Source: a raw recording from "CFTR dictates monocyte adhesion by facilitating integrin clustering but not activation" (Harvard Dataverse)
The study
The authors ask whether and how CFTR, the channel mutated in cystic fibrosis, influences monocyte adhesion through integrins. Flow-chamber movies were recorded on three days, with or without the chemokine CCL2 and with 0, 10 or 50 µM CFTR inhibitor.

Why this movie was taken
It is one of many fields collected to compare conditions, not chosen for what it shows. Here: 50 µM inhibitor (compound and timing not recorded), no CCL2 (inferred from the folder label). Monocyte source is not recorded for this assay; other folders use human blood monocytes. The paper describes a chamber coated with P-selectin and ICAM-1. Single panel, transmitted light with DIC-like relief, no fluorescence; integrins are not labelled, so their state cannot be seen. Dark bands at top or bottom appear to be channel walls. Flow runs right to left (inferred); shear stress and time since perfusion began are unknown. 30 raw frames, 0.1 s apart, 0 to 2.9 s (rate inferred), about 0.97 µm per pixel (inferred). Fixed contrast, no registration or shading correction. 'Adherence' names the assay, not each cell's behaviour.

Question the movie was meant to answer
How do individual monocytes behave on the coated surface under flow in this condition?

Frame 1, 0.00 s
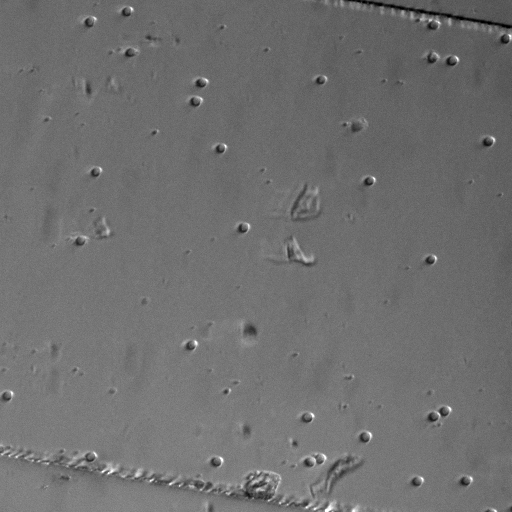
Monocytes patrol blood vessels by being caught from flow and then deciding whether to stay, and this chamber reduces that decision to two ligands. In leukocytes generally, P-selectin binds PSGL-1 through bonds that form and break quickly, so a cell tethers and rolls. ICAM-1 holds it firmly only once β2 integrins such as LFA-1 shift to a high-affinity state, a shift that surface-bound chemokines like CCL2 can trigger through G-protein signalling. Without CCL2 here, any arrest would have to rely on selectin bonds, basal integrin activity or an effect of the CFTR inhibitor; one field cannot separate these.

About thirty cells lie scattered across the channel, mostly singly, with two pairs touching near the lower wall. Nearly all are compact, smooth and round, in sharp relief at about the same focus, so they are probably at or close to the coated floor, and they have not visibly spread or polarised. One larger, flatter, granular body in the upper half may be a spread or damaged cell. Blurred dark spots probably lie out of the focal plane.

Roundness fits rolling, freshly arrested or drifting cells alike, so adhesion cannot be read yet. The coming frames test which cells hold position against flow and which travel downstream.

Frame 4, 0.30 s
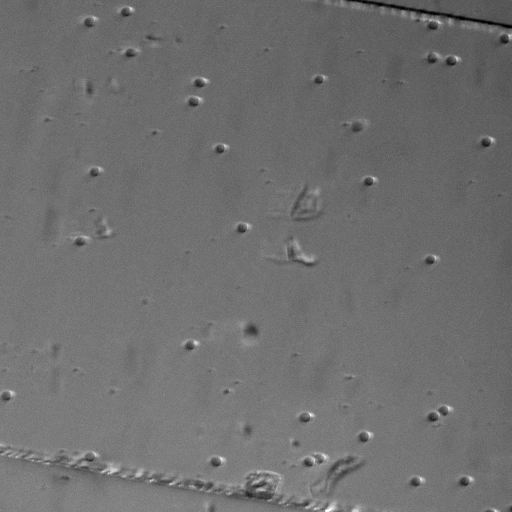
The cells are starting to differ in how tightly the surface holds them. Relative to fixed debris, several round monocytes slip downstream by about 1.5 to 2 µm in these 0.3 s, including the close pair in the upper left, a cell in the upper middle, one in the lower half between the two touching pairs and one by the upstream edge. That is roughly 5 to 7 µm/s, which fits slow rolling on P-selectin, where bonds would break at the rear as new ones form ahead. Most others, including both touching pairs, creep only about 0.3 to 1.3 µm, so they are held harder but not arrested. Four cells show no travel at all: two beside particles on the left, one against the upper wall and one just below it. No in-focus cell crosses the field at the much faster speed expected of unbound cells.

Rotation cannot be seen and shear is unknown, so gliding close to the floor remains possible. No cell spreads; the apparent elongation at 0.30 s also affects fixed debris, so it is motion smear. The interval is too short to infer integrin state.

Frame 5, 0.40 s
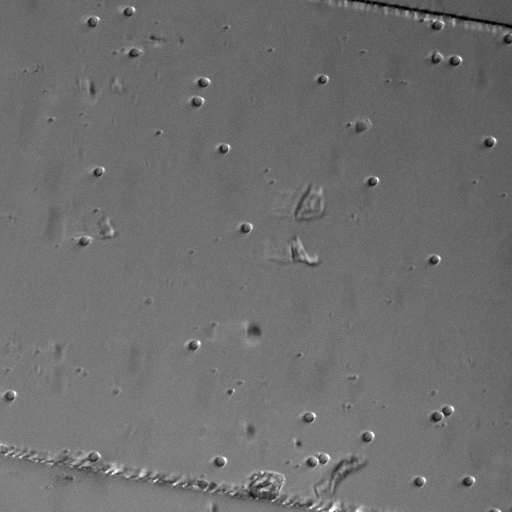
Over this tenth of a second, the monocytes mostly hold their places on the surface. Nearly every round cell appears to jump upstream by 3 to 4 µm, but the fixed debris jumps just as far, so the whole field shifted and the cells did not crawl. Relative to that debris, none is displaced by more than about 0.6 µm, and both touching pairs keep their spacing. The larger granular body also moves with the debris, so it is probably attached.

This limits speed more than it proves firm adhesion. A cell rolling at the 5 to 7 µm/s seen earlier would advance only 0.5 to 0.7 µm here, close to the error left by the smear at 0.30 s. Slow rolling, pauses on selectin bonds and arrest all remain possible. Outlines are round again, with no visible spreading, which supports motion smear as the cause of the earlier elongation.

A very faint streak parallel to the walls now runs in from the upstream side. It is probably an unbound cell crossing hundreds of micrometres within one exposure, about a thousand times the distance the surface cells manage.

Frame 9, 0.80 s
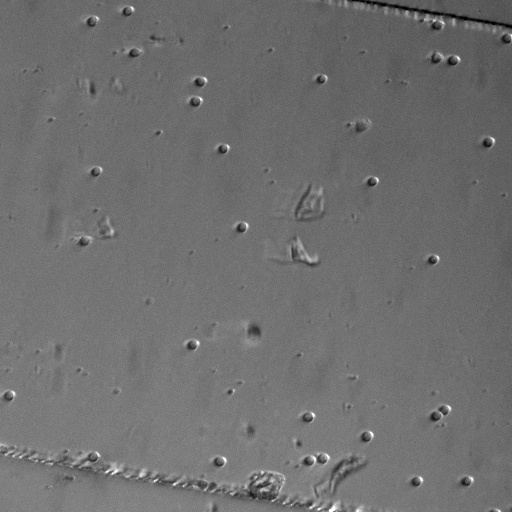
The monocytes now separate by how well their bonds resist flow: many creep downstream while a few stay put. With fixed debris in register over these 0.4 s, the single cell left of the central debris advances about 4 µm and several others about 3 µm, or roughly 7 to 10 µm/s. Most move 1 to 2 µm, and four do not move measurably. The leader's advance is uneven: about 3.3 of its 4 µm come in the last two tenths, a burst near 16 µm/s. Such unequal, jerky travel fits rolling on P-selectin with few load-bearing bonds. In neutrophils on P-selectin, each break of a membrane tether is followed by a forward microjump [PMC4928115]; tethers cannot be resolved here. The stationary cells could be integrin-arrested or merely paused.

Neighbours behave independently. In the touching pair beside the lower wall, the downstream cell pulls about 2 µm away, while in the other pair the upstream cell closes on its slower partner.

Faint streaks parallel to the walls pass downstream at 0.40 to 0.50 s and again at 0.60 to 0.70 s. They are probably two unbound cells moving at about 3 mm/s or more, which suggests the slow cells are restrained by the surface.

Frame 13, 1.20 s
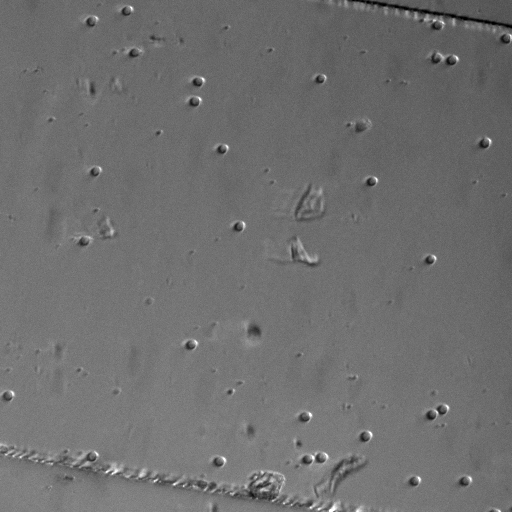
The monocytes keep sorting into creepers and holders, and none visibly detaches or spreads. With fixed debris in register over these 0.4 s, the cell left of the central debris advances another 3 µm, as do three other single cells, at roughly 7 to 8 µm/s. Most move 1 to 2 µm, while the four holders, including the one touching the left-hand debris, do not move. That a fast cell stays fast could mean a lasting shortage of bonds or ligand beneath it, though most of its peers have changed pace, and debris may be holding some stationary cells.

The fastest travel now comes from the touching pair farther upstream. Its upstream cell had closed to contact, and both then lurch forward in the same tenth of a second, the downstream one by about 2 µm (near 20 µm/s) and its partner by 1 µm. Over the interval the front cell gains about 2 µm. A push or wake from the closing partner may have broken its rear bonds, although two unrelated breaks could coincide. The recently separated pair near the lower wall instead advances together at nearly constant spacing. Near the upper wall, the upstream cell approaches a stationary one.

All this fits slow selectin rolling; what integrins contribute remains unreadable.

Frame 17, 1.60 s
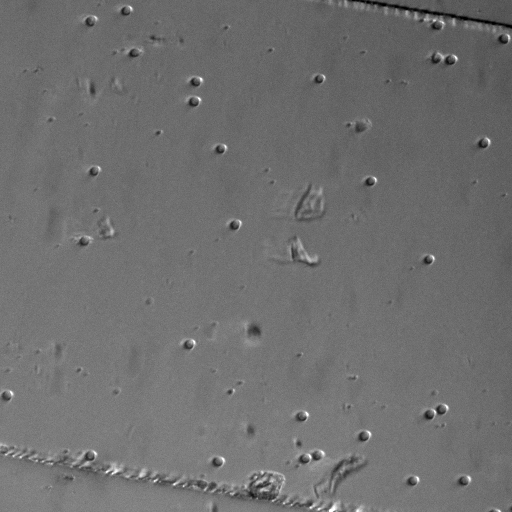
The monocytes' grip is changing from one moment to the next, while the four holders stay locked. With fixed debris in register, the cell left of the central debris advances about 3.7 µm in 0.4 s, roughly 9 µm/s, and it has been among the faster cells for three intervals. It is the exception: the cells that matched or beat it in the previous 0.4 s now mostly cover 1 to 3 µm. Most cells creep 1 to 2 µm, still compatible with selectin rolling on a shifting set of bonds.

The holders include the cell touching the left-hand debris and one against the upper wall, beside particles or wall material. Mechanical trapping could therefore mimic integrin arrest.

In the pair beside the lower-wall debris, the upstream monocyte speeds up and closes in, travelling 4 µm to its partner's 2.8 µm and veering about 2.6 µm away from the wall. In the last tenth of a second both burst forward together, by 1.8 and 1.3 µm, so these neighbours may be mechanically linked through contact or local flow; chance is not excluded. In the pair farther upstream, the downstream cell keeps drawing ahead. No cell visibly spreads or washes away.

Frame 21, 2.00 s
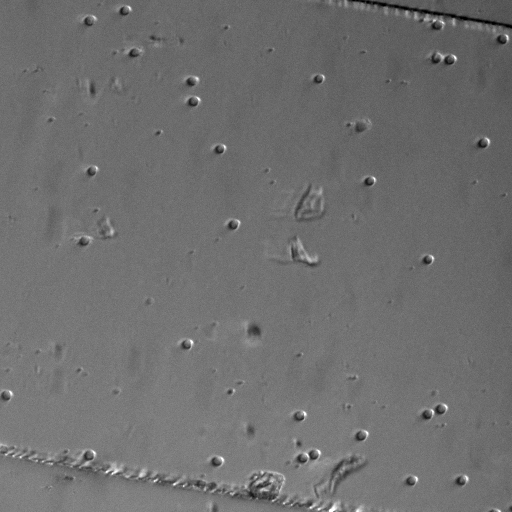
The monocytes' grips are proving changeable as well as unequal, as expected if each cell hangs on a small, shifting set of bonds. With fixed debris in register, the cell left of the central debris, among the fastest for three intervals, advances only about 1.5 µm in 0.4 s, roughly 4 µm/s. That weakens the idea of a lasting shortage of bonds beneath it; it may have gained bonds or reached denser ligand.

In the upper-left pair, one monocyte slips about 3.8 µm while its neighbour moves about 0.7 µm. About 3 µm of that comes in the last two tenths, at 12 to 18 µm/s, and carries it past the neighbour. Their closeness makes a flow difference an unlikely sole cause, so local attachment or ligand density probably differs. A single cell in the lower half makes a similar one-tenth jump of 1.3 µm and then slows, as if one load-bearing bond gave way and others took up the load.

The pair beside the lower-wall debris now travels together, about 2 to 3 µm, while in the pair farther upstream the downstream cell still draws ahead. Most others creep about 1 to 2 µm, and the same four holders stay put. No cell visibly spreads or detaches, so transient selectin bonds remain the simplest explanation, with integrin contribution untested.

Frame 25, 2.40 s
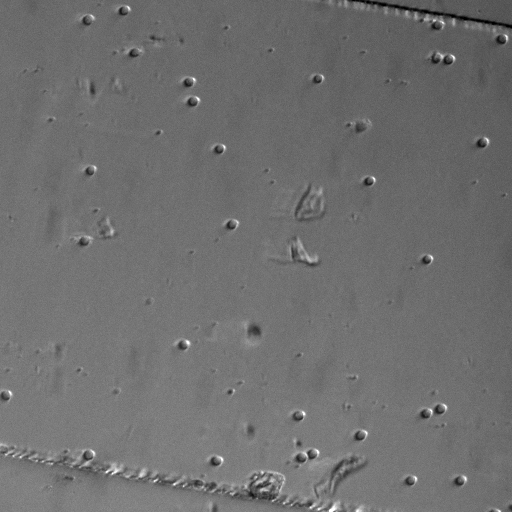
Slow creep continues, and the fast role has passed to other monocytes, which supports small, changing bond sets over fixed cell types. With fixed debris in register, the cell downstream of the blurred spot in the lower half now leads, advancing about 3.5 µm in 0.4 s (roughly 9 µm/s). It does so in a burst: it creeps 0.5 to 0.6 µm per tenth, then lurches 1.8 µm (18 µm/s) in the last one, as a cell would on losing a load-bearing rear bond. The earlier leader beside the central debris stays slow, at about 1.6 µm.

Some differences do last: in the upper-left pair, one monocyte again slips about 2.9 µm while its neighbour moves 0.5 µm, so that contrast is unlikely to be a momentary pause. The pair beside the lower-wall debris slows to 1 to 1.5 µm, still together. Near the upper wall, the upstream cell closes further on its stationary neighbour.

Another faint wall-parallel streak at 2.30 s continues downstream at 2.40 s, and a second appears in the lower half at 2.40 s. Both are probably unbound cells travelling at 3 mm/s or more, again implying that the creepers are restrained. None visibly spreads or detaches; integrin contribution remains unreadable.

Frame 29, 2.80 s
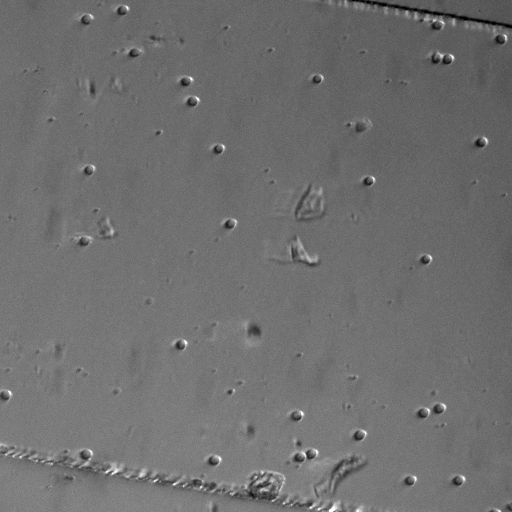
The monocytes go on much as they began: most held loosely enough to creep, a few held fast. With fixed debris in register, most move 1 to 2 µm downstream in 0.4 s, about 2 to 5 µm/s. The recent lower-half leader brakes smoothly, from about 1.1 to 0.2 µm per tenth of a second, as if new bonds took up the load after its burst. The cell beside the central debris keeps its slow pace of 1.6 µm. A cell beside the lower wall takes its turn, with a jump of about 1.1 µm in one tenth and then a slowdown.

In the upper-left pair, one monocyte slips another 2.8 µm while its partner moves 0.4 µm. This repeated contrast strengthens the case for a lasting local difference in grip, probably in ligand beneath each cell or PSGL-1 on it. Near the upper wall, the upstream cell comes into contact with its stationary neighbour, which does not measurably budge.

Overall, most monocytes behave as slow rollers, though rotation is never resolved. None visibly spreads, and three of the four holders sit by particles or wall, so integrin arrest remains possible but unproven. Any inhibitor effect requires comparison with untreated fields.

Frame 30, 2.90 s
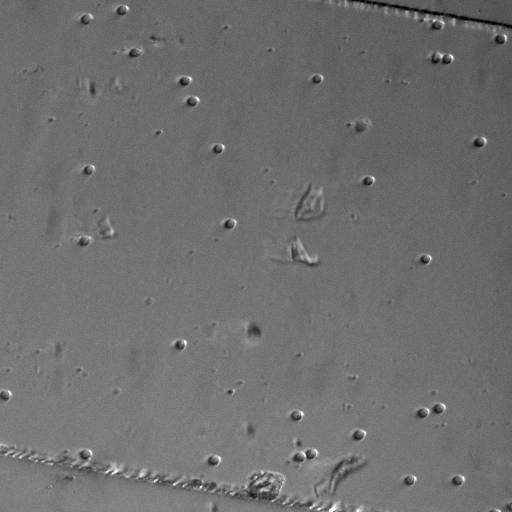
Over this last tenth of a second the monocytes barely move, and the distinction between creepers and holders stands. With fixed debris in register, most creepers advance 0.1 to 0.5 µm, as rolling at a few µm/s predicts, while the holders shift by no more than about 0.1 µm.

The solitary cell near the upstream edge, below the upper-wall pair, stands out with a step of about 1.2 µm (12 µm/s), after creeping 0.2 to 0.4 µm in each of the tenths just before. It may have just lost a rear bond, although no bond is visible. In the upper-left pair, the faster monocyte advances about 1.1 µm while its partner moves 0.2 µm, in line with their lasting difference in grip. The upper-wall pair remains in contact, its downstream member still holding.

No monocyte visibly spreads or detaches. The movie ends with selectin-like creep, broken by short bursts, as the likeliest behaviour, and integrin activity and any inhibitor effect unresolved.

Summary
Under flow, a leukocyte's speed on a coated surface reflects a balance between drag and adhesive bonds. In other work, short-lived P-selectin bonds support rolling and activated integrins on ICAM-1 support arrest. Here about thirty round monocytes lay scattered at 0.00 s. The jump by 0.40 s was mostly a 4 µm shift of the whole field. Measured against fixed debris from 0.40 to 2.90 s, 25 cells crept about 4 to 18 µm downstream, averaging roughly 2 to 7 µm/s (median 3.4). Four round cells did not measurably move. Creep was jerky: about half the creepers made at least one burst of 1 to 2 µm in a tenth of a second, then braked over the next few tenths. The lead therefore changed: the cell beside the central debris was fast until 1.60 s, then slowed, while one in the lower half burst forward by 2.40 s. In the upper-left pair, one cell overtook its neighbour, which also crept, at about 2 µm/s, between 1.80 and 2.00 s. Brief streaks at 0.40–0.50, 0.60–0.70, 2.30–2.40 and 2.40–2.50 s were probably unbound cells at 3 mm/s or more, implying that the creepers are restrained. No tracked cell visibly spread, polarised or detached.

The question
Mostly answered for behaviour, not for the inhibitor. Comparing 0.40 with 1.60, 2.40 and 2.90 s shows clearly that most monocytes move slowly downstream, in creep and bursts, while four round cells and the attached granular body hold position. Slow selectin rolling is the likeliest reading, but rotation is unresolved and shear unknown. The four holders could be integrin-arrested, trapped by particles or wall, or paused longer than 2.5 s. No creeper visibly converted to lasting arrest, though 3 s is short for that. Two untreated fields from the same day contain the same two classes, with holders at about a third of cells and creepers at a median 2.2 to 2.3 µm/s. Two further inhibitor-only fields hold about 45% and 65%, so fields differ too much for this one (about 15%) to show a drug effect. In one field with CCL2 and the same inhibitor dose, nearly nine in ten cells hold still, so widespread holding is possible at this dose; whether CCL2 caused it needs replicate fields.

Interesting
First, holders and creepers look like separate groups: four cells moved less than 0.5 µm, while the slowest creeper covered about 4 µm in 2.5 s. The rise of holding in the CCL2 field fits integrin arrest, and in neutrophils P-selectin alone can activate nearby β2 integrins within a second [PMC9692129]; but three of these four sit by particles or wall. I am confident of the gap but not its cause. Blocking β2 integrins, or adding EDTA to release divalent-cation-dependent adhesion, on a debris-free surface would help.

Second, the upper-left neighbours differed nearly fourfold in distance as one overtook the other. Similar local flow suggests differing PSGL-1 or patchy ligand. The difference is clear; the cause is a guess. Labelling PSGL-1 and P-selectin, and checking whether successive cells slow at the same spots, would separate these.

Third, creepers lurch and brake, and both touching pairs near the lower wall included a burst shared within one tenth of a second. In rolling neutrophils, breaking one tether gives such a forward microjump [PMC4928115]. I am sure of the bursts, but the bond breaks are inferred and two shared bursts could be chance. Headings also scatter about 6° around the flow axis, and the pair beside the lower-wall debris is only the steepest of that spread, so deflection by debris is not needed. Membrane dye with faster imaging would show tethers, and tracer beads would map the flow.

